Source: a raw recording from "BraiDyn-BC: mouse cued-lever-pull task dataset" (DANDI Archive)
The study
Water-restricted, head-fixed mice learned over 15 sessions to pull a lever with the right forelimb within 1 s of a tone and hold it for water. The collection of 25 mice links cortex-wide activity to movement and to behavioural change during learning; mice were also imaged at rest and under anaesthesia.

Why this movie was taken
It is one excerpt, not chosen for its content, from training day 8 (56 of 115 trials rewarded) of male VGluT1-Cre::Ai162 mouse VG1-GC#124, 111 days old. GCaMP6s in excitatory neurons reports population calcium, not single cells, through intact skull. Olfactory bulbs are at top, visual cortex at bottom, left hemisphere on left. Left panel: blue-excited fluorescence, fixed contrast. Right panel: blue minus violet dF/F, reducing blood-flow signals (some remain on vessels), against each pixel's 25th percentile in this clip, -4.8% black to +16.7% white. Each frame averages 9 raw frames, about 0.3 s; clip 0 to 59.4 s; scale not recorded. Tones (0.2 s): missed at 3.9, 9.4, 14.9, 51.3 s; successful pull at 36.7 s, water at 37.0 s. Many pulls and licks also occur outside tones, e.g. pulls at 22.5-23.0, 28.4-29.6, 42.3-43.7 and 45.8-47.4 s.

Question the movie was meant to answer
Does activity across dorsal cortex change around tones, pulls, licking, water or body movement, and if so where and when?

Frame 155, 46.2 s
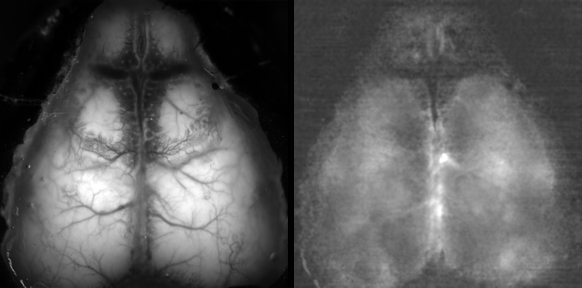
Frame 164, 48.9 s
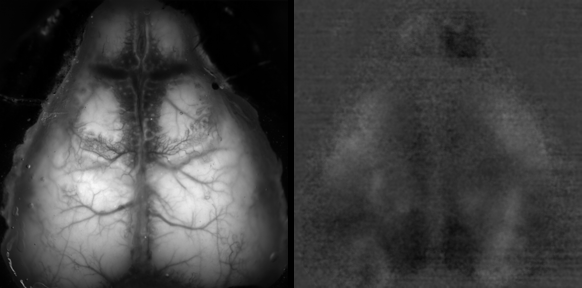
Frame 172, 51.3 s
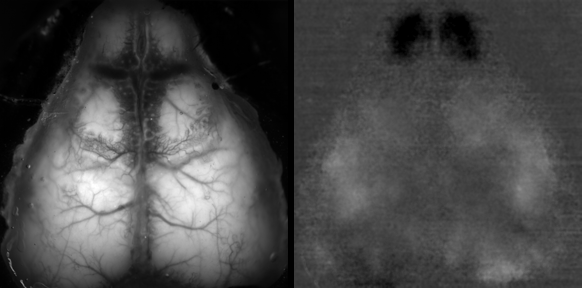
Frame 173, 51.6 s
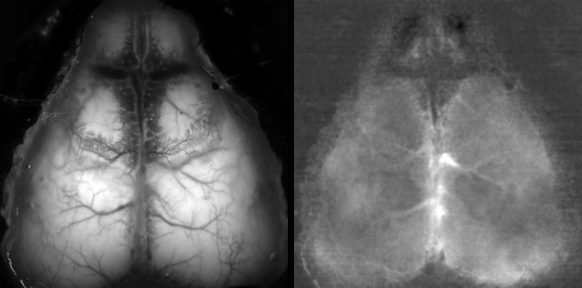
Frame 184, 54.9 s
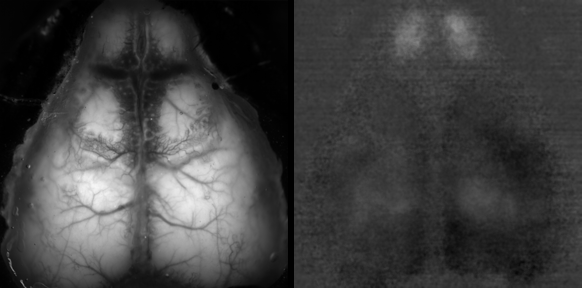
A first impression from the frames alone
The olfactory bulbs run an almost opposite cycle to cortex, with a deep quiet-waiting low that switches late to a strong pulse. Frames show: both bulbs are near baseline or weakly low at 49.2 s, then sit far below baseline at 50.7-51.3 s while lateral cortex is rising. They only recover partly at 51.6 s and become bright after cortex has already surged (still bright at 54.3 s). The same order recurs: low at 15.0-15.9 s, among the brightest of the clip at 16.8 s; low at 55.8 s, bright at 59.4 s. Established: mitral and tufted cells express VGluT1 and follow sniffing and arousal. Inference: the bulbs may report a sniffing bout placed after the action, perhaps checking for the outcome, and a breathing pause or slow breathing during waiting. The deep low means that bulb output falls clearly below its usual level, not just that sniffing is absent.

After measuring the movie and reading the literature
Smell-centre activity tends to lag cortex
In mice pulling a lever for water, activity in the smell centres (olfactory bulbs) tended to rise about a third to one second after the average cortex (30 of 45 measurable movement bouts in four mice) and in this mouse sank during still waiting; sniffing or arousal is the likely but unmeasured cause.

What cannot be tested comes first: no airflow, pupil or violet frames were available, and one rewarded pull cannot separate outcome checking. The cause of the bulb signal is therefore inferred.

What is seen is a real bulb low and late pulse. As the mouse waits still after 49 s, both bulbs sink to about -4% (up to -5.3% in the unclipped blue panel) while lateral cortex drifts up. Cortex surges at 51.6 s and peaks at 52.5 s; the bulbs peak at 53.7 s. The same order follows lows near 15 and 56 s. It survives without violet subtraction (r=0.99).

The title's opposite cycle is wrong. Zero-lag correlation is positive in six of six movies; here 0.61, rising to 0.81 with the bulb 0.6 s later. Bout by bout, the bulb rises later than mean cortex in 30 of 45 measurable bouts across four task mice (6 of 10 here), and earlier in 11. Bootstrapped lag excludes zero in two of four mice. The delay is against frontal and average cortex. Visual cortex is itself late in two mice, and there the bulb trails it by 0.3 s or not at all. A 0.3 s lag also persists under anaesthesia.

The waiting low is less general: it beats shifted data in two of four task mice, and cortex is low before bouts too. Relative to a delayed cortical copy the bulb is lower before only 32 of 55 bouts, significantly in one mouse and not here, despite the striking 49.5-51.3 s example. Output below 'usual' cannot be claimed: zero is the 25th percentile.

The likeliest account (65%) is sniffing and arousal outlasting movement. At rest, eight of thirteen pulses had no recent lick or pull, but bulb signal followed body movement (0.75; -0.15 in one task mouse). Known work shows bulb cells changing with inhalation without odour. The nearest paper is the source, which already says the bulb matches pupil dilation after the pull; a lag figure and its scatter are what is left.

Could processing have made it? Averaging nine raw frames limits lag to about one frame and aliases breathing; the ripple is shared with the sinus. Wide-field projection mixes cell layers and nerve input. The 25th-percentile baseline creates negatives, and black clipping hides depth. Averaging cannot delay one region of the same frame, but one-minute excerpts leave 13-15 bouts per task mouse. Full sessions with nostril video and pupil would decide it.

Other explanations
1. Outcome-checking sniff after action, about 5%. The needed test, rewarded against missed pulls, cannot be run: 1 hit, 4 misses. Pulses follow all 5 tones, misses peaking at 1.8-2.4 s (4.1-11.8%), hit at 4.4 s (12.3%). 8 of 13 rest pulses occur with no recent action or reward. For: the hit pulse was the largest, though 11.8% after a miss is close.
2. Bulb-specific quieting below resting output, about 10%. Test run and mostly against: after subtracting a leaky copy of cortex, bulb is below prediction before 7 of 13 bouts here (mean -0.45%, P 0.12), and 32 of 55 over four task mice; only rec_16130769 is clear (11 of 15, P 0.00). For: at 49.5-51.3 s prediction -0.15%, blue bulb -4.0%. Zero is the 25th percentile, so about a quarter of frames are negative by construction.
3. Blood flow or motion, about 10%. Against: blue-only trace, bilateral. For: sinus signals remain and share the ripple; inferred violet tracks bulb at r 0.49-0.54 in two other movies.
4. Delayed cortical copy or different indicator kinetics/decay, about 10%. For: leaky fit r 0.86 here and 0.78 in rec_16130666. Against: 0.38 at rest, 0.40 and 0.27 in two task mice.

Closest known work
Nearest: PMC12307678 (opened). Same dataset; already groups OB with visual and other sensory areas on a pupil-like course after the pull. New here: only a lag figure, its bout-to-bout scatter, and the low in some mice.
PMC6306510 (opened, passages): awake mitral/tufted baseline activity varies with inhalation duration without odour, and cites rapid-sniff changes; whole-cell, no lever or cortex.
PMC3610170 (opened, passages): awake mitral/tufted population calcium predicted by sniff timing; odour imaging, no cortex.
PMC7378796 (opened, passages): sniff-locked bulb cells without odour, by brain state.
PMC8007577 (opened, passages): breathing regime and brain drive by state; rat LFP.
PMC10936853 (opened, passages): mitral inhibition before reward, locked to odour rather than licks; odour task.

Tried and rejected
Opposite-phase account: rejected (zero-lag r positive in 6 of 6 movies). Subtraction artefact: blue-only trace keeps lows and pulses. Leaky copy of cortex: good in 2 of 4 task mice, poor in the other 2 and at rest. Systematic excess low before bouts: not found in main (7 of 13, P 0.12) or in 2 of the other 3 task mice. Bulb-specific lateness: not supported against visual cortex. Breathing pause: untestable at 0.3 s frames; ripple persists in lows. Outcome coding: untestable with one hit. Bout-average lag in rec_16130824 unusable (-2.46 to 1.7 s). Ten literature searches (titles/abstracts only) found no bulb-cortex lag in an odour-free motor task; absence there is weak evidence.

